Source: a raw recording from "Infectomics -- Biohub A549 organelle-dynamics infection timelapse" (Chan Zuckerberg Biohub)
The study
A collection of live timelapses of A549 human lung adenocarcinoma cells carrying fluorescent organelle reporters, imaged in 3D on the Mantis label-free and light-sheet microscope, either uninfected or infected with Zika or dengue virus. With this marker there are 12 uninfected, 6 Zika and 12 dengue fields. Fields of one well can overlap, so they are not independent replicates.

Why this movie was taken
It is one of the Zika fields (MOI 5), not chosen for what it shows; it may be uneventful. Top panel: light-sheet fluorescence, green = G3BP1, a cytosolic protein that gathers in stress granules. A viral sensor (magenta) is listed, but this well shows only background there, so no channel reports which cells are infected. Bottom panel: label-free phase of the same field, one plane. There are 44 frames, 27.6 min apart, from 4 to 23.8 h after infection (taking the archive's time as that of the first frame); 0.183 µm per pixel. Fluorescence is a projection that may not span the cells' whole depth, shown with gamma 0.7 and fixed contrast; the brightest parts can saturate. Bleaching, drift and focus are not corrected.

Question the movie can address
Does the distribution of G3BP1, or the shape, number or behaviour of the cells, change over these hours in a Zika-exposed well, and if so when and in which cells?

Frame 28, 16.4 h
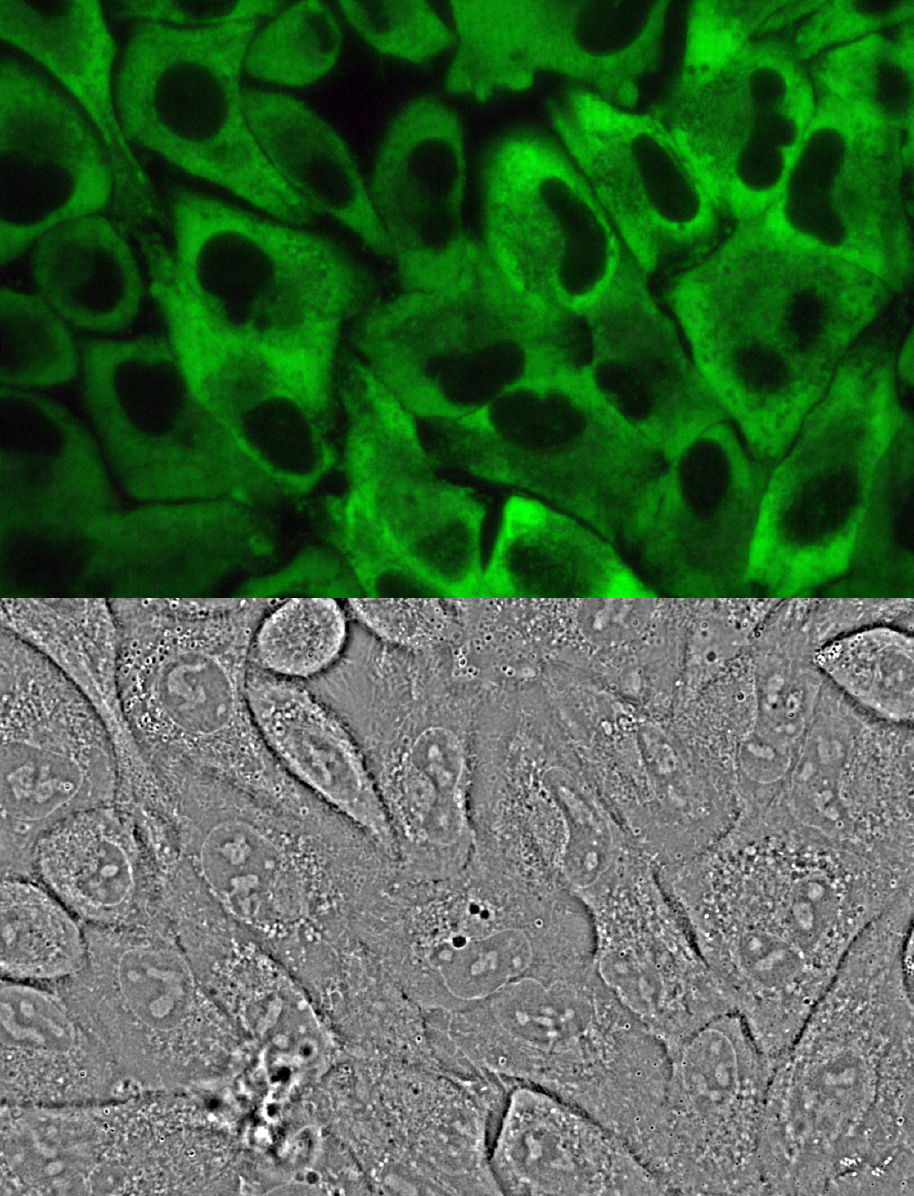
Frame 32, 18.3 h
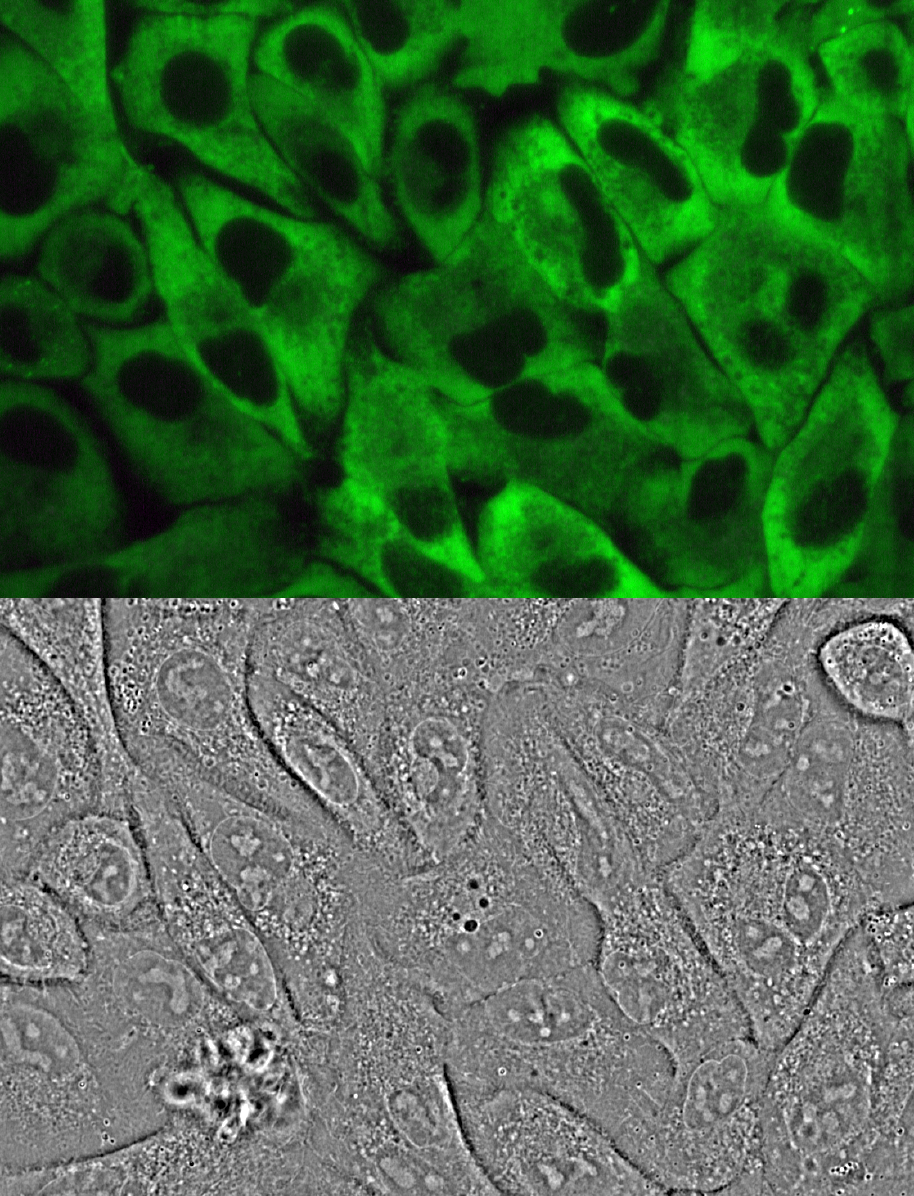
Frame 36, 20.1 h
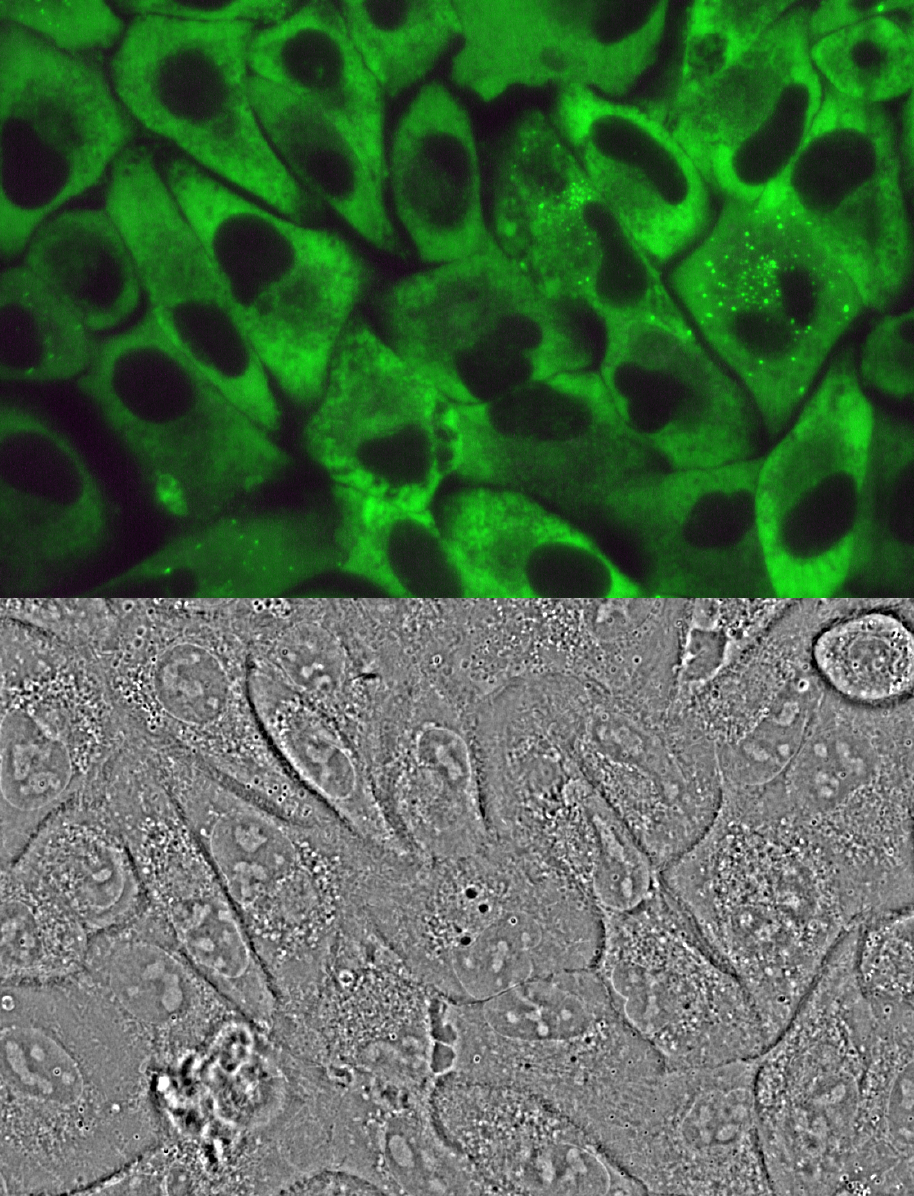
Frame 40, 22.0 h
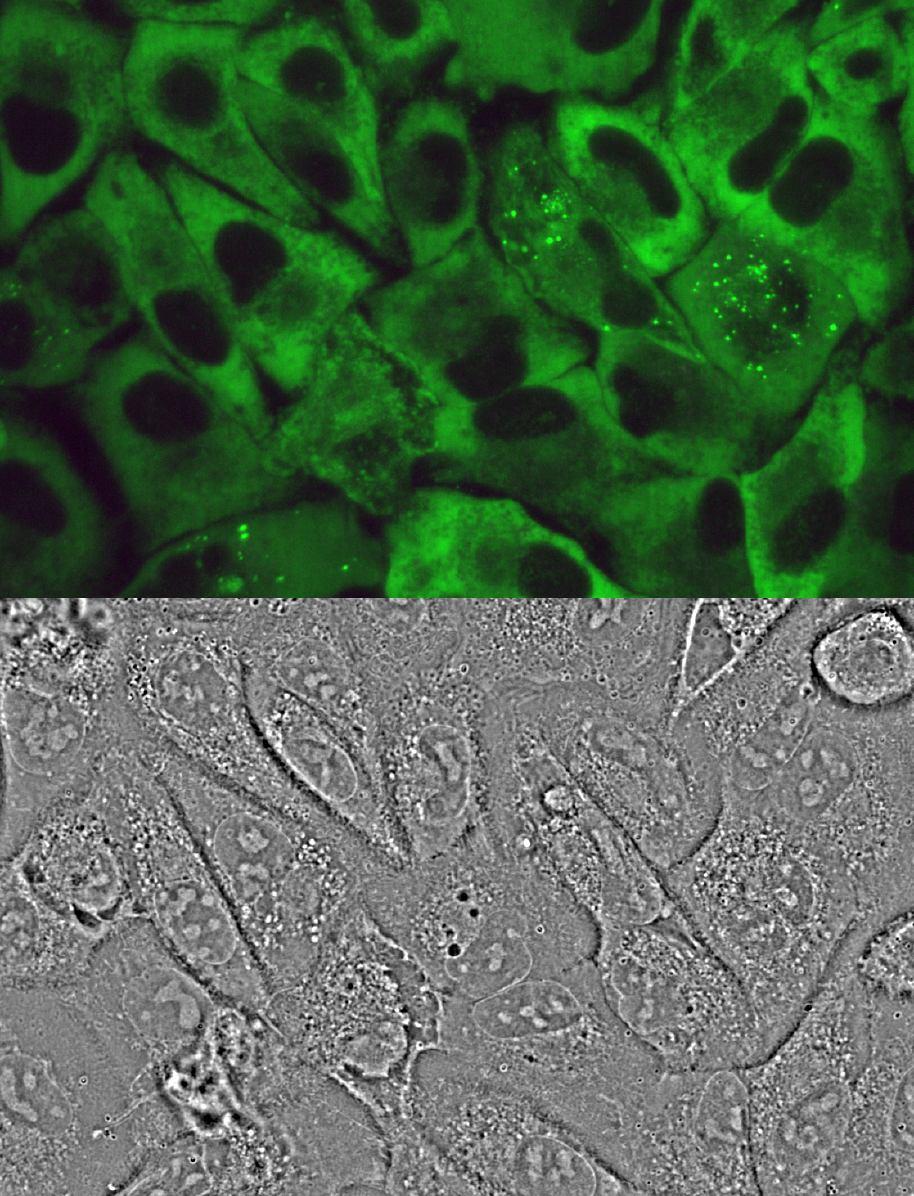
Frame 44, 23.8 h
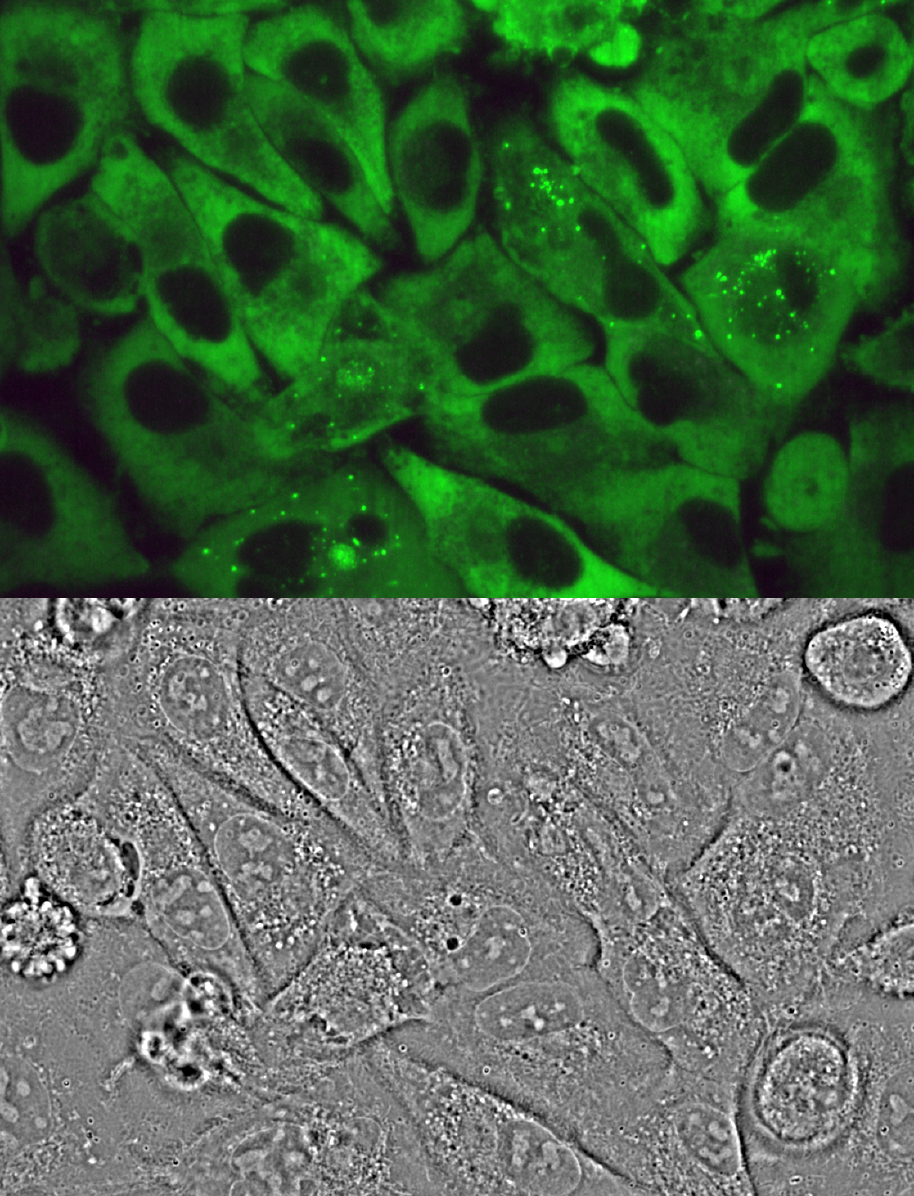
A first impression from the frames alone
Diffuse G3BP1 falls strongly in two focus-forming cells, probably by more than their small foci can hold. Frames: at 18.3 h the left daughter is about as bright as its sister. By 20.1 h it is visibly dimmer and stays so, while the sister beside it remains bright, so bleaching or illumination is a poor explanation. The cell beside the remains dims from about 20 to 22 h, when its foci are still few. The binucleate cell forms foci while keeping much of its diffuse signal. Inference: G3BP1 may be lost by cleavage, degradation, reduced synthesis or leakage, or the cell may thin or leave the imaged depth. Simple transfer into granules should conserve the cell total.

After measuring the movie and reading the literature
Infected-well cells balloon as their G3BP1 fades
In a Zika-exposed well, two of two dimming cells opened large fluid spaces at about the time they lost some 30-40% of the brightness of a stress-granule protein spread through them; the bright dots that formed held too little to explain it, but whether the protein was diluted, leaked out or lost could not be tested.

Several deciding tests cannot be run here: there is no whole-cell volume, inert cytosolic marker, permeability dye or infection marker. The cause is therefore untested.

The dimming is real in 2 of 2 cells named. The left daughter's cytoplasmic brightness fell 42% from 18.3 to 23.8 h; its sister did not change overall and the rest of the field fell 4%. Its ratio to the sister went from 0.89 to 0.51, whatever the outline margin. The cell beside the dead remains fell 30%. The one measured cell in this movie with foci but no spaces, the binucleate cell, did not dim. Bleaching does not explain this.

Foci hold 3-8% of the daughter's signal, against a 28% fall in its outlined total. Moving G3BP1 into foci is not enough. But the images are projections that may not span the cell, so swelling, thinning or movement in depth could produce some or all of the apparent loss.

The first reader missed that both cells open large G3BP1-free spaces, seen in fluorescence and phase. In the daughter these appear at f33, reach about a quarter of the non-nuclear area at f35, then shrink. Dimming starts as they appear; they precede only its sharpest step. At that step the raw non-nuclear total is unchanged and a space brightens, as mixing would give. Against this, the sister-normalised total falls 14% at that step, the totals fall before and after it, and the ratio of nuclear to cytosolic signal rises in both cells, as leakage might give. Dilution remains the leading cause at about 45%, leakage about 30%.

By eye, one similar cell is present in each of 2 of 3 other Zika fields, 002000 and 002001. The first was not measured, and in the second the totals did not clearly fall. A third Zika field shows spaces and mild dimming without clear foci. The one uninfected field viewed shows none. In the dengue field focus-bearing cells look bright. All Zika fields are from one well.

Zika-induced paraptosis-like vacuolization is established, and a modest population-level G3BP1 decrease is reported in Huh7. The nearest opened papers do not join the two in the passages read; the primary vacuolization paper could not be opened. What is left as new is a coincidence measured in two cells: a new case of a known cytopathic process.

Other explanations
1. Partial loss by leakage through a damaged membrane (about 30%). For: outlined total -28%; nucleus/cytosol ratio rises in the daughter about 0.10 (f32) to 0.28 (f40) and 0.20 (f44), and in the other cell 0.15 (f32) to 0.32 (f42), though out-of-focus light and a falling denominator can give part of this. Against: absolute nuclear signal changes little in the daughter (0.046 to 0.054, noisy, maximum 0.088); cells stay spread. 2. Thickness or imaged depth only (about 12%). For: the projection may not span the cell. Against: sister and binucleate cell unchanged. 3. Proteolysis, turnover or reduced synthesis (about 10%). For: modest G3BP1 decrease in Zika-infected Huh7. Against: no cleavage product there; level signal after the fall here. 4. Transfer into foci as sole cause (about 3%): foci hold 3-8% of the signal. 5. Bleaching or illumination (below 1%): sister flat, field -4%.

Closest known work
Nearest opened: PMC7508361 (passages), Zika-infected human myoblasts with caspase-independent, paraptosis-like vacuolization; same kind of vacuole, no G3BP1 in the passages read. PMC6613768 (passages): Zika in Huh7, modest G3BP1 decrease, no cleavage product, changed nuclear/cytoplasmic distribution; population blots and fixed cells over days, no link to vacuoles in the passages read. PMC6971992 (passages): review of ER-derived vacuoles and paraptosis-like death seen by time-lapse. PMC5470047 (Monel 2017; tried, not in the open collection): the primary vacuolization paper, known here only through the other two; it may show cytosolic marker loss. PMC10830107 (abstract only): G3BP1-dependent condensation of flavivirus RNAs. Left as new: only the single-cell coincidence of spaces, dimmer soluble G3BP1 and foci, in 2 cells measured.

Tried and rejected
Field-wide bleaching does not explain the fall. The first binucleate polygon missed most of that cell and was replaced. In 002001 measured totals did not clearly fall, and its tip patch (0.192 to 0.039) lies in a space, so it is not diffuse loss. Conservation at the step holds in raw values but not after normalising to the sister, so it is weak evidence. A strict order of spaces, dimming and foci was dropped: the first dimming and first spaces share a frame. The total for the cell beside the remains was set aside because its outline is uncertain. Outlines and patches were placed by hand by one observer, not blinded.

